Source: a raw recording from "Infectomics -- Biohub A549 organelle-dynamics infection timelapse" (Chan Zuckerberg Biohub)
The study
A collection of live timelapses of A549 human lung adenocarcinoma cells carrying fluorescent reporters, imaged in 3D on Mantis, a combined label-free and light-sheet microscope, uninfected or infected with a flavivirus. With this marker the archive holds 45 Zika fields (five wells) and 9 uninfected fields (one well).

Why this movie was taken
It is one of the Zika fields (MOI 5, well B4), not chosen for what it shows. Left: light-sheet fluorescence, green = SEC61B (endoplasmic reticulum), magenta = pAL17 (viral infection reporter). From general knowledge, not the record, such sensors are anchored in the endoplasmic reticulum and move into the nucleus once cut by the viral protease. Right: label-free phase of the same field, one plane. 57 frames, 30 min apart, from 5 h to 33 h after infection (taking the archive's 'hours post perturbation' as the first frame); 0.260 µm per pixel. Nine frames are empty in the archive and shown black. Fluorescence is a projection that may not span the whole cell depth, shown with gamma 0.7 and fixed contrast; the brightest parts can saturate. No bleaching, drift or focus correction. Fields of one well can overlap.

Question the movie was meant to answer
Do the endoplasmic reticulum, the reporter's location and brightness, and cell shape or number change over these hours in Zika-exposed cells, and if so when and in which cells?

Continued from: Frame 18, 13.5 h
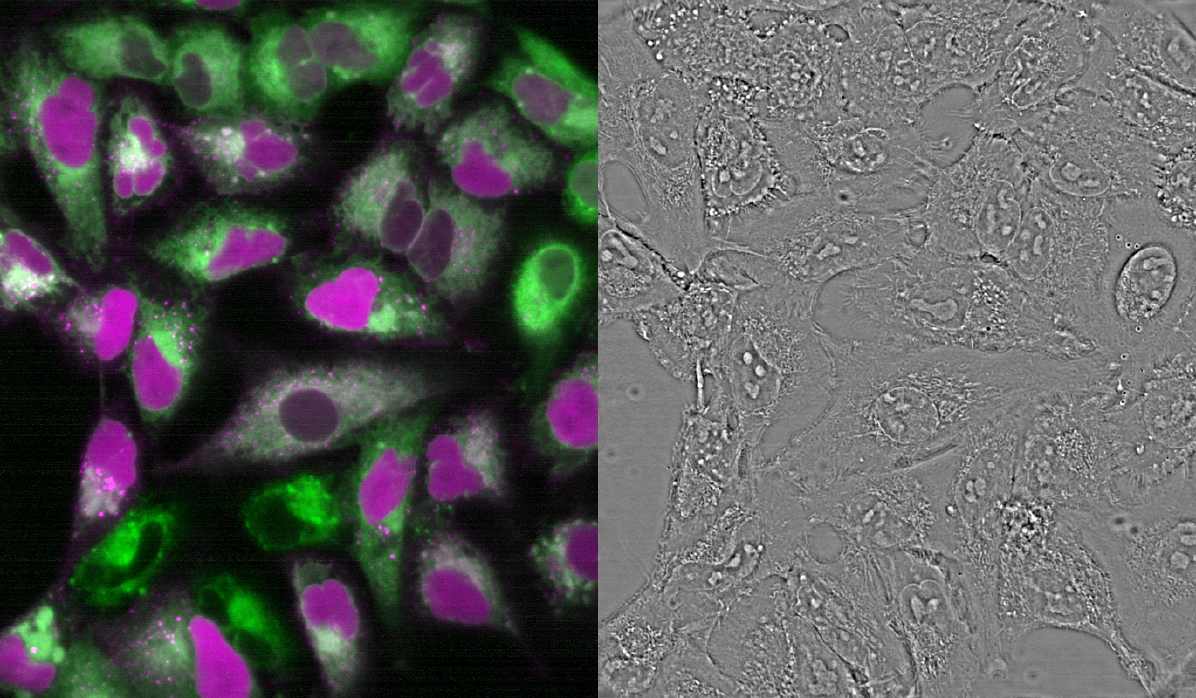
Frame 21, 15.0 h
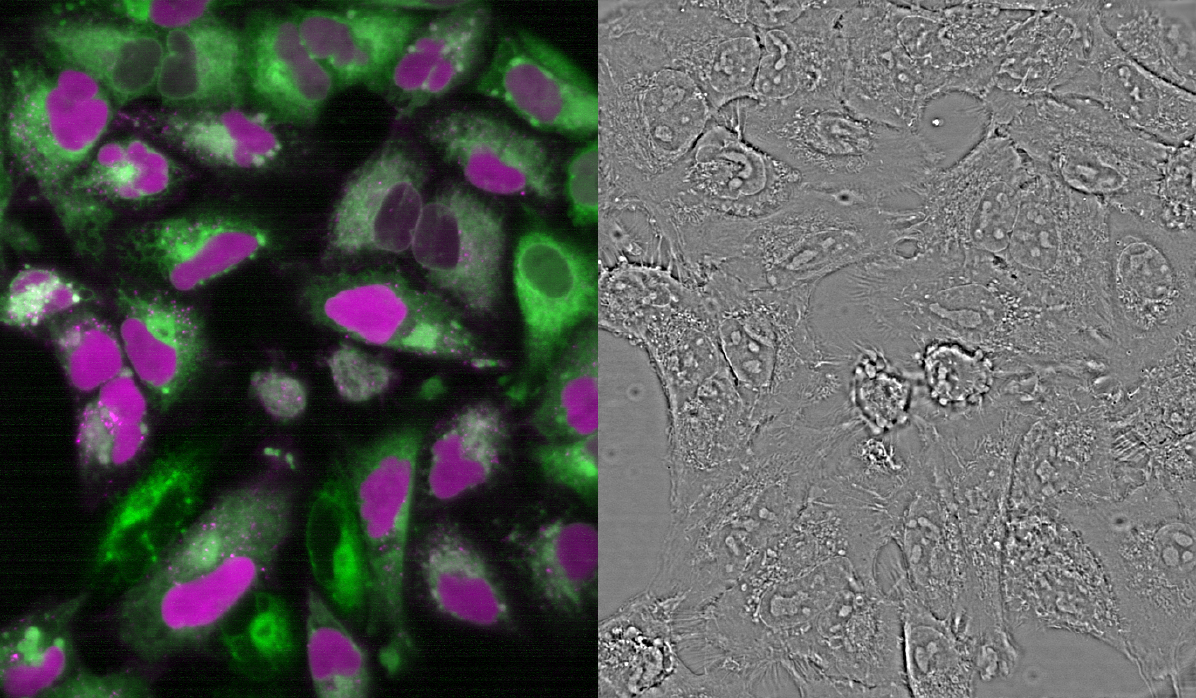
A large cell with little nuclear pAL17 is probably dividing. At 13.5 and 14 h it is spread with a smooth nucleus; at 14.5 h it is pulling in its long edge and the nucleus looks squarer, but is still bounded. By 15 h two small, similar, blebbing bodies without visible nuclei lie side by side. Cortical contraction as daughters leave mitosis can bleb in this way; the violence of it and a nearby SEC61B-positive fragment leave apoptosis possible, and re-forming nuclei would decide. Its nuclear pAL17 stayed well below the cytoplasmic level, as in uninfected cells, so it entered this contraction without detectable protease release.

Most reporter-positive neighbours differ: by 15 h their nuclei typically hold about twice as much pAL17 as the cytoplasm. The recent daughters lose the strand between them and come together, their nuclei still rich in pAL17.

In the 10 h daughters, SEC61B beads increase again at 14 h and persist at the margins, and by 15 h a nearby reporter-poor cell has packed ER into a compact ring beside its nucleus. Uninfected reporter-poor cells keep an even reticular ER, so viral remodelling is plausible here although infection cannot be read. The brightest pAL17 nucleus stops rising.

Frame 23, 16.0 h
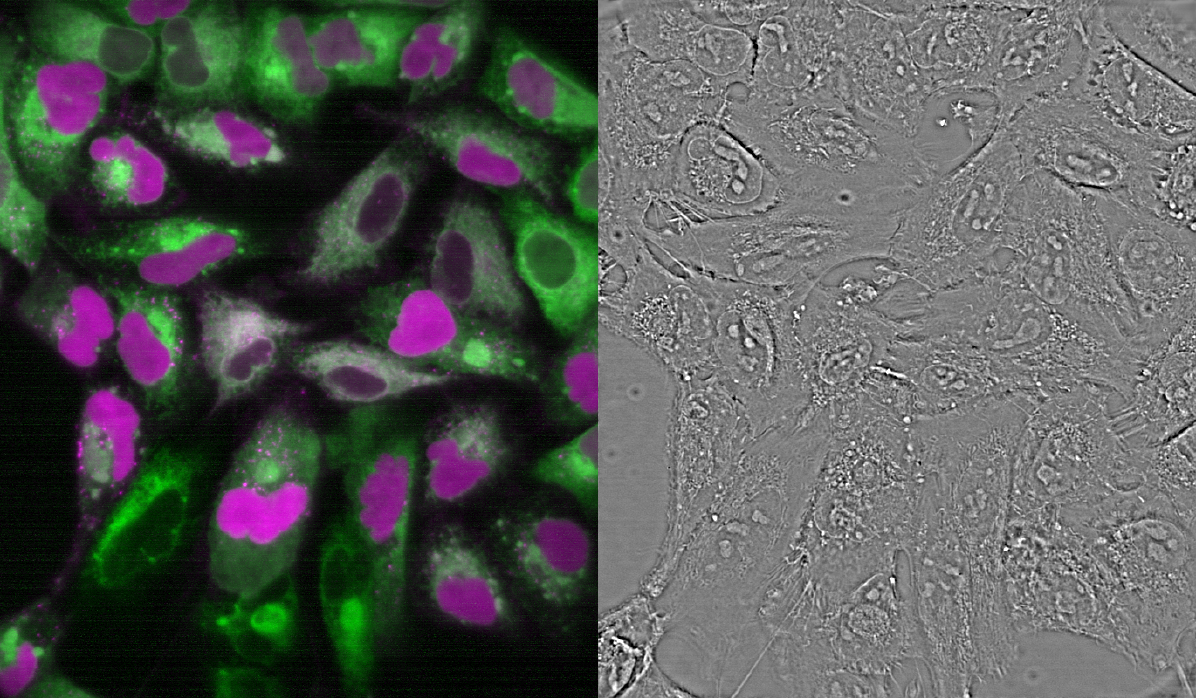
The contracting cell has divided. By 15.5 h its blebbing bodies are two spread cells, each with a SEC61B-rimmed nucleus, and by 16 h nucleoli are visible in phase. The blebbing was probably cortical contraction as the daughters exited mitosis. Their pAL17 stays mainly cytoplasmic, with dim nuclei, as in the mother. Mitosis therefore does not by itself send reporter into the nucleus; most of theirs is probably still membrane-anchored, whereas the bright nuclei of other daughters likely re-imported an already soluble pool.

In a large interphase cell, a nucleus rich in pAL17 bends from an elongated shape into two lobes around a compact two-marker body, without losing its envelope. Viral remodelling and centrosomal organelle crowding could both explain this. The reporter-poor cell with the ring of packed ER keeps it, so such a body lasts at least an hour.

The lowest of the clustered reporter-positive cells stretches away from its neighbours. Nuclei that brightened earlier now level off or fade slightly, perhaps because most of their reporter has been freed and fluorescence is declining across the culture.

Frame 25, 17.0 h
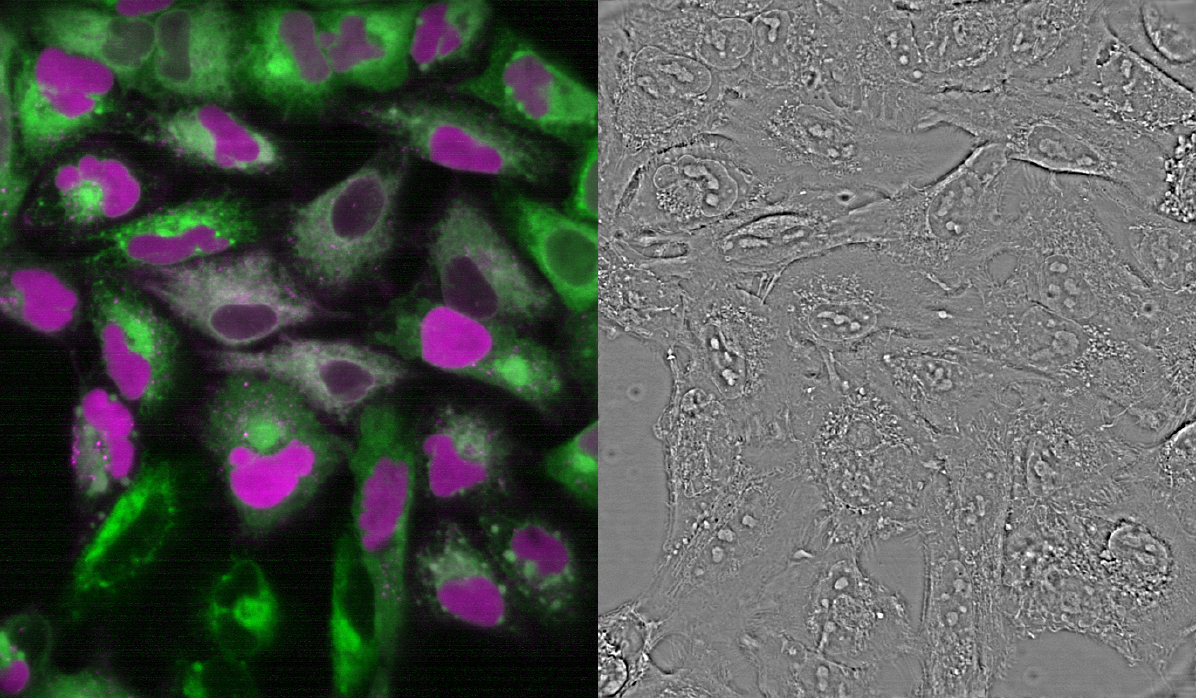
The daughters of the 15 h division return to an ordinary interphase form without releasing their reporter. Between 16 and 17 h the upper one spreads into a broad ER network as its small, lobed nucleus opens into a smooth oval. pAL17 stays with SEC61B in the cytoplasm and at the nuclear envelope, which supports a mostly membrane-anchored pool and gives no sign of substantial protease cleavage.

Cells with pAL17-rich nuclei go the other way. The large bilobed nucleus curls further around its SEC61B-rich body as the cell's long end retracts, the upper daughter of the first division gains rounded lobes, and two neighbouring nuclei become notched beside dense ER. In A549 cells, Zika replication vesicles gather on one side of the nucleus at the microtubule-organizing centre (PMC13288479), so viral remodelling is now plausible. Still, folded nuclei were present at 5 h and in reporter-poor daughters, so contraction or ordinary centrosomal crowding could contribute. None of these nuclei clearly brightens further, as expected if most of their reporter was already freed.

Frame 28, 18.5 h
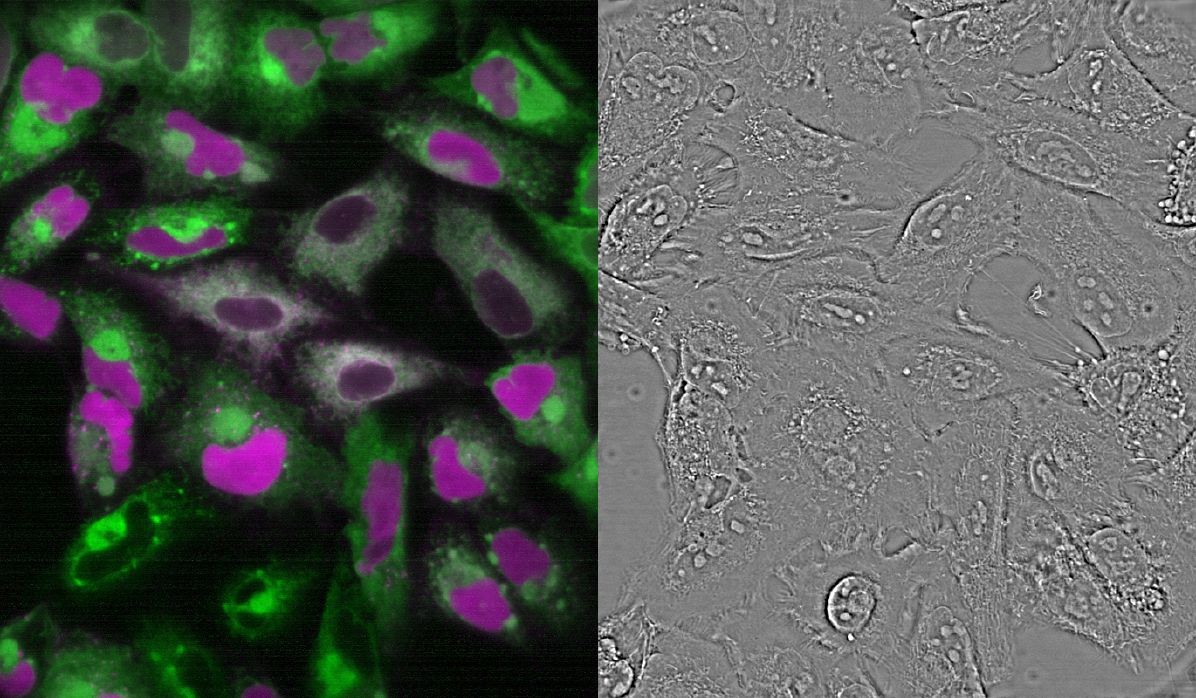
Cells with pAL17-rich nuclei are packing ER membrane into discrete bodies beside deformed nuclei, making viral remodelling the more likely explanation. In the large bilobed cell and several others, the SEC61B mass becomes rounder and sharper-edged, while another long nucleus gains a membrane-filled indentation. Four nearby cells with mainly cytoplasmic pAL17 keep reticular ER and smooth oval nuclei. That pairing fits Zika factories in protease-positive cells: in infected A549 cells, replication vesicles and modified ER cluster at the microtubule-organizing centre (PMC13288479). Dense ER patches cover about 4% of cell area here, against under 1% in uninfected fields at the same hour. A reporter-poor cell forms a similar body; its infection is unreadable, but uninfected reporter-poor cells show none. Protein aggregation or centrosomal crowding may still contribute.

The cell with the smooth, very bright nucleus condenses its body first, then contracts abruptly between 18 and 18.5 h. Its trailing edge leaves taut fibres, and its nucleus becomes heart-shaped but retains pAL17, arguing against mitotic envelope breakdown. A reporter-poor cell below also rounds, with a bounded nucleus still visible; division or death is undecided.

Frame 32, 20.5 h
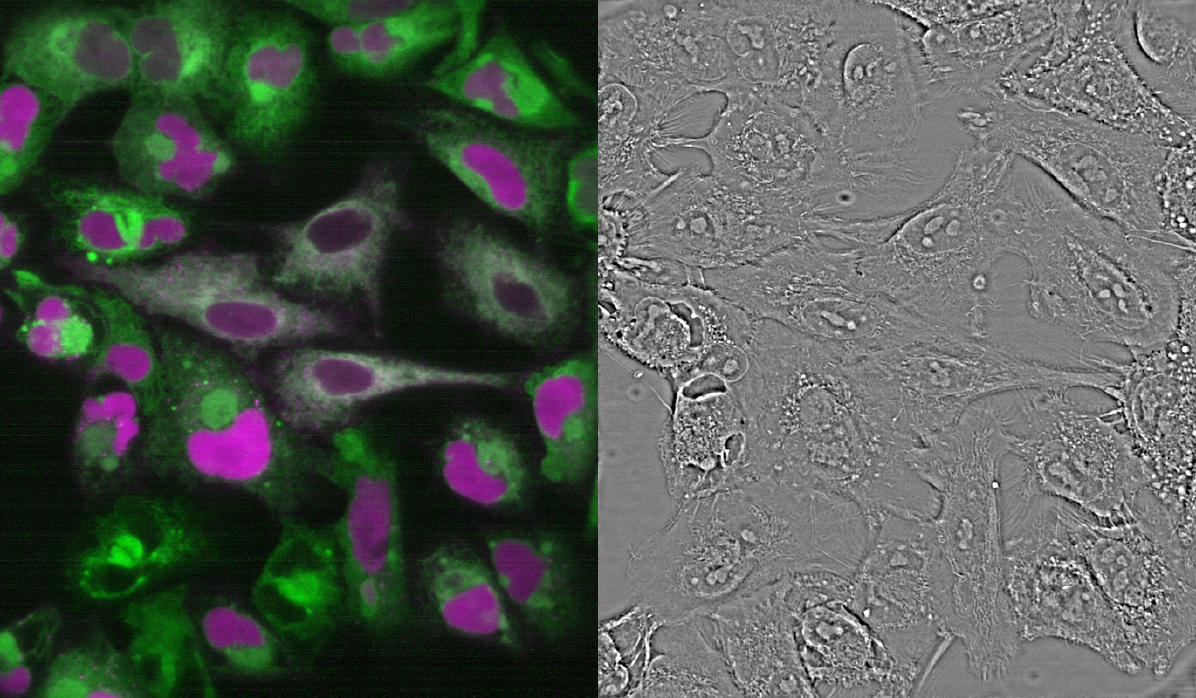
Cells are now moving over and into one another, and one reporter-positive cell may be being engulfed. It moves in from the culture's edge, presses against a neighbour by 20 h, and by 20.5 h is rounded inside a hollow rimmed by the neighbour's SEC61B-marked ER. Entosis would explain this, but overlap in projection could look the same. The neighbour's compact ER body disappears between 19.5 and 20 h as its nucleus rounds, so either these bodies can disperse or the incoming cell displaced or covered it. In the large bilobed cell the body stays round and sharp-edged, which still suits viral remodelling.

The reporter-poor cell that rounded at 18.5 h has respread without dividing, so that contraction was neither mitosis nor death.

A second, later round of reporter release may be starting. The two sisters born near 15 h, until now with mainly cytoplasmic pAL17, show nuclei about a quarter fuller at 20.5 h than at 19 h while their ER stays reticular. Two weakly reporting sisters near the upper edge, born at 13.5 h, also begin to brighten. Without mitosis, this could be protease release, but the rises are small, and two similar cells nearby stay dim.

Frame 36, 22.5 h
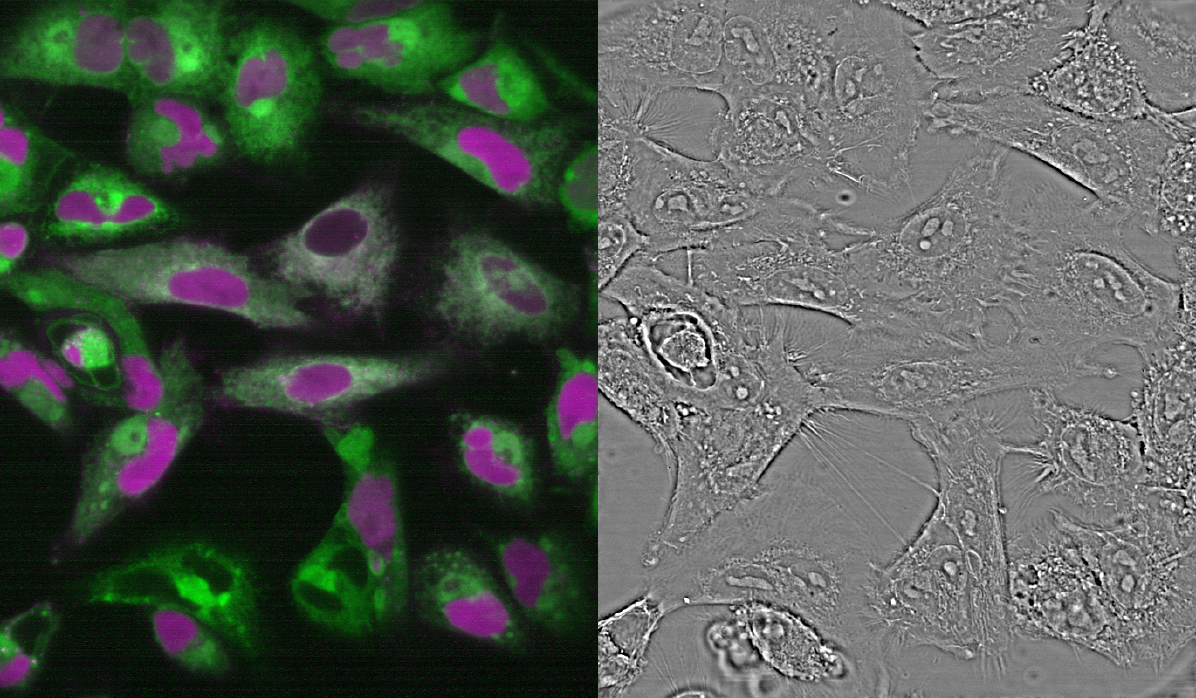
The two sisters born near 15 h now clearly release pAL17 without mitosis, ten hours or more after most of the culture. In the long cell and its lower sister, nuclei already slightly fuller at 20.5 h brighten stepwise until they exceed the cytoplasm about twofold by 22.5 h, while their envelopes stay intact. Rising almost in step, they may have inherited one infection from their mother, or been infected together. Two similar cells lag behind: one keeps a dim smooth nucleus, while in the other ER crosses or folds the nucleus and its exposed parts are only starting to brighten. A field-wide intensity shift is therefore unlikely. ER around the two rising nuclei stays largely reticular, suggesting that cleavage becomes detectable before a compact ER body forms.

The apparently engulfed cell remains in a sharply bounded, fluid-filled cavity lined by its neighbour's ER, strengthening the cell-in-cell reading. It shrinks and less of its nucleus is visible, but it has not fragmented, so its fate is open.

The large bilobed cell contracts into a spindle, and its ER body shows a pale centre, perhaps membrane packed around the centrosome or a replication region. A lower reporter-positive cell blebs strongly from 21 h with its nucleus still bounded, favouring stress or early death over mitosis.

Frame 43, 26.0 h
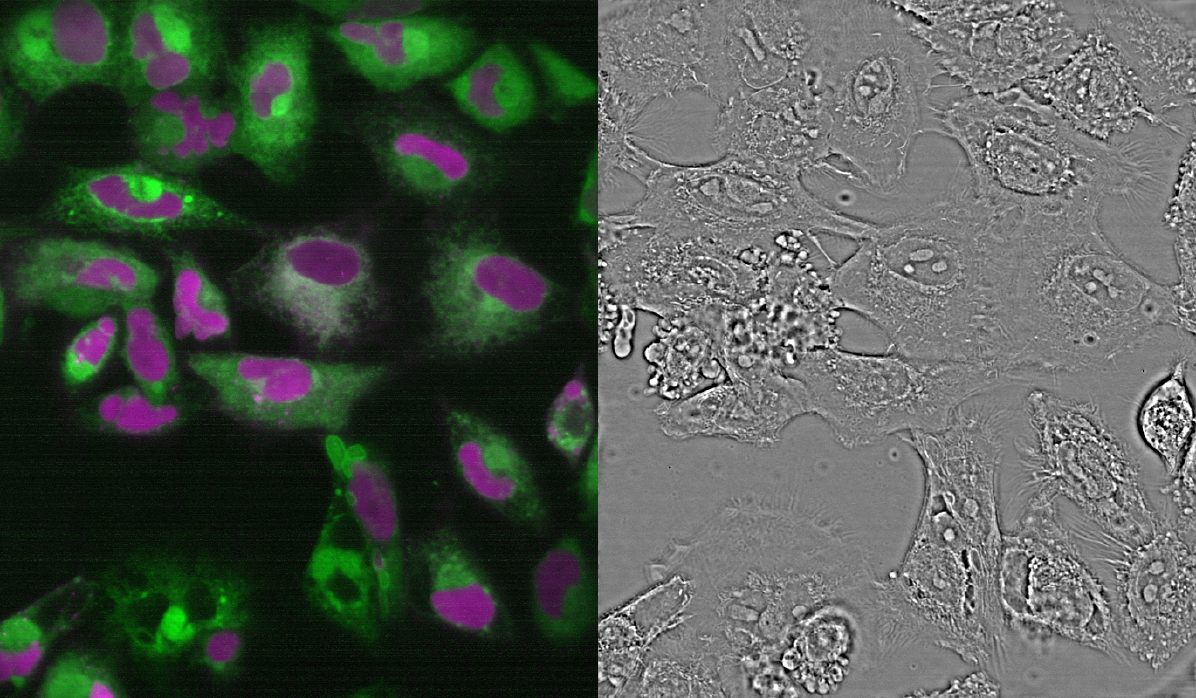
Protease release of pAL17 extends to the next pair of slow cells, sisters born at 7.5 h, and one early releaser dies. In the right-hand sister, nuclear reporter exceeds the cytoplasm by 23 h; in the left it nearly doubles from 22.5 h and only just passes the cytoplasm at 26 h. The right nucleus, crossed or folded by ER at 22.5 to 23 h, opens into an oval as it fills, so deformation can precede full release. The earlier responders show the opposite order: the long cell shortens and its nucleus indents from 24 h, and its lower sister becomes notched by 25.5 to 26 h. Their cytoplasmic pAL17 wanes relative to SEC61B faster than in uninfected cells, as expected if an anchored pool is being cut.

The first cell to show a strong nuclear rise, with the heart-shaped nucleus, collapses into blebs at 23 h and stays shrunken, which fits apoptosis.

The "engulfed" cell leaves its cavity by 23.5 h with a full pAL17-rich nucleus; it escaped or merely overlapped. The large cell whose ER body had a pale centre loses nuclear reporter and rounds at 23 h; probable mitosis, though I cannot trace two daughters. The lower blebbing cell's nucleus shrinks, leaving stress or early death open.

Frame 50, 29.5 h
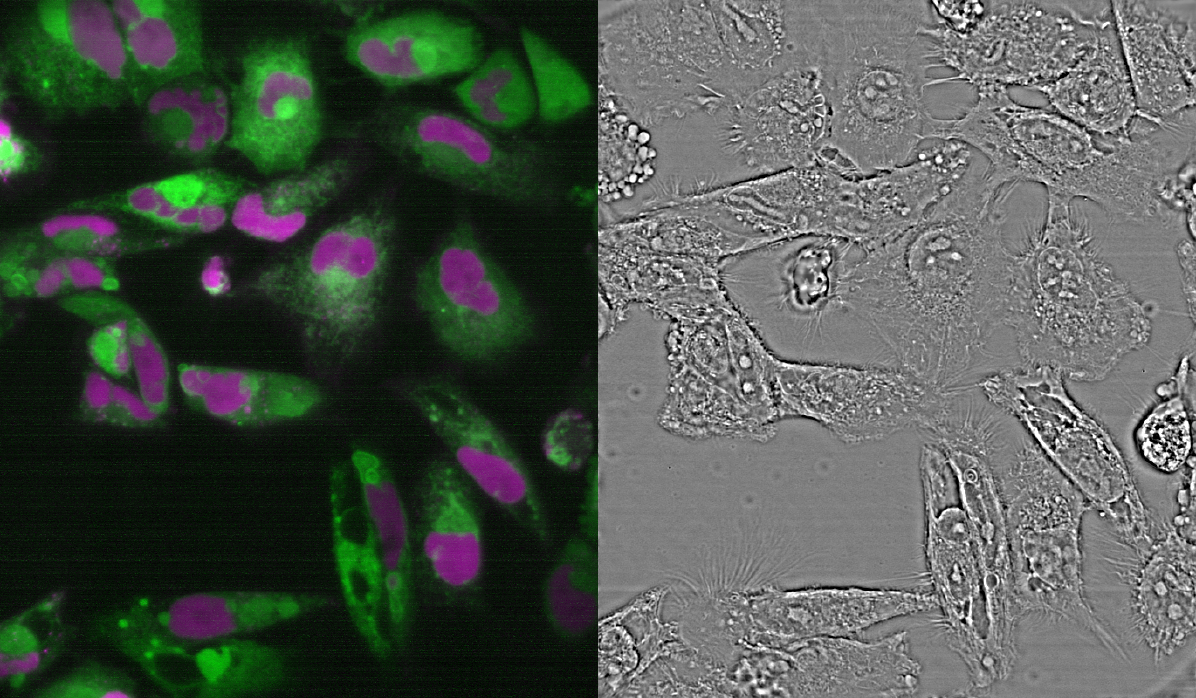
Nuclear bending accompanies reporter release in the last two slow responders. At 26 h both have smooth oval nuclei. The left nucleus doubles its pAL17 by 29.5 h and splits into two lobes from 28 h; the right one, which released earlier and had already been folded once, becomes bilobed by 29.5 h as its cytoplasmic reporter wanes. The left cell bends while much pAL17 is still in reticular ER, so bending need not await complete cleavage. Viral perinuclear remodelling is a likely cause, probably with cytoskeletal force, but the order varies between cells and one curved nucleus at lower right straightens over the same hours, so the deformation can reverse.

In an SEC61B-rich interphase cell with a curved nucleus, the ER body enlarges and the nucleus divides into several connected lobes.

The blebbing cell near the lower edge respreads by 28 h with a large smooth nucleus, so strong blebbing here was survivable. A small shrunken body rich in pAL17 does look like a dying cell or shed fragment, and a blistered cell enters at the left, but most cells remain attached.

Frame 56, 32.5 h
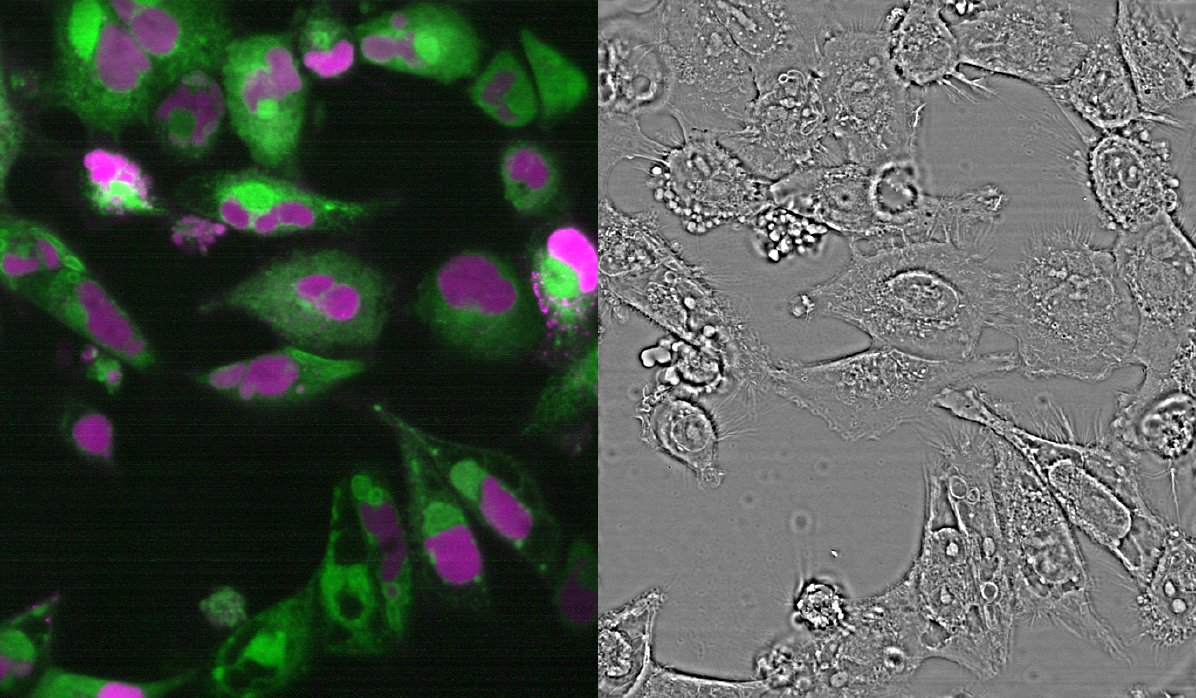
Cell death becomes more frequent, and each collapse is abrupt. A spread cell near the lower edge, probably the one that blebbed earlier and recovered, contracts by 30 h and is granular debris by 30.5 h, its nuclear pAL17 gone. The SEC61B-rich cell of the left cluster shrinks from 31.5 h and fragments by 32.5 h. Above it, a cell with a curved pAL17-rich nucleus around a large ER body stays elongated until 32 h, then seems to collapse into reporter-filled blebs within half an hour. Apoptosis fits, and Zika could drive it through prolonged ER stress, but two blistered, very pAL17-bright cells remain attached, so reporter load does not set death timing. In A549 cells, gathering viral membranes into aggresome-like bodies delays death (PMC13288479), which could help explain why cells carried ER bodies for many hours first.

Two lower-right cells gather reticular ER into rounded bodies while their nuclei stay oval, so ER compaction need not bend the nucleus. The right slow responder's bilobed nucleus largely rounds up by 32 h, so bending is reversible even after release; the left stays bilobed.

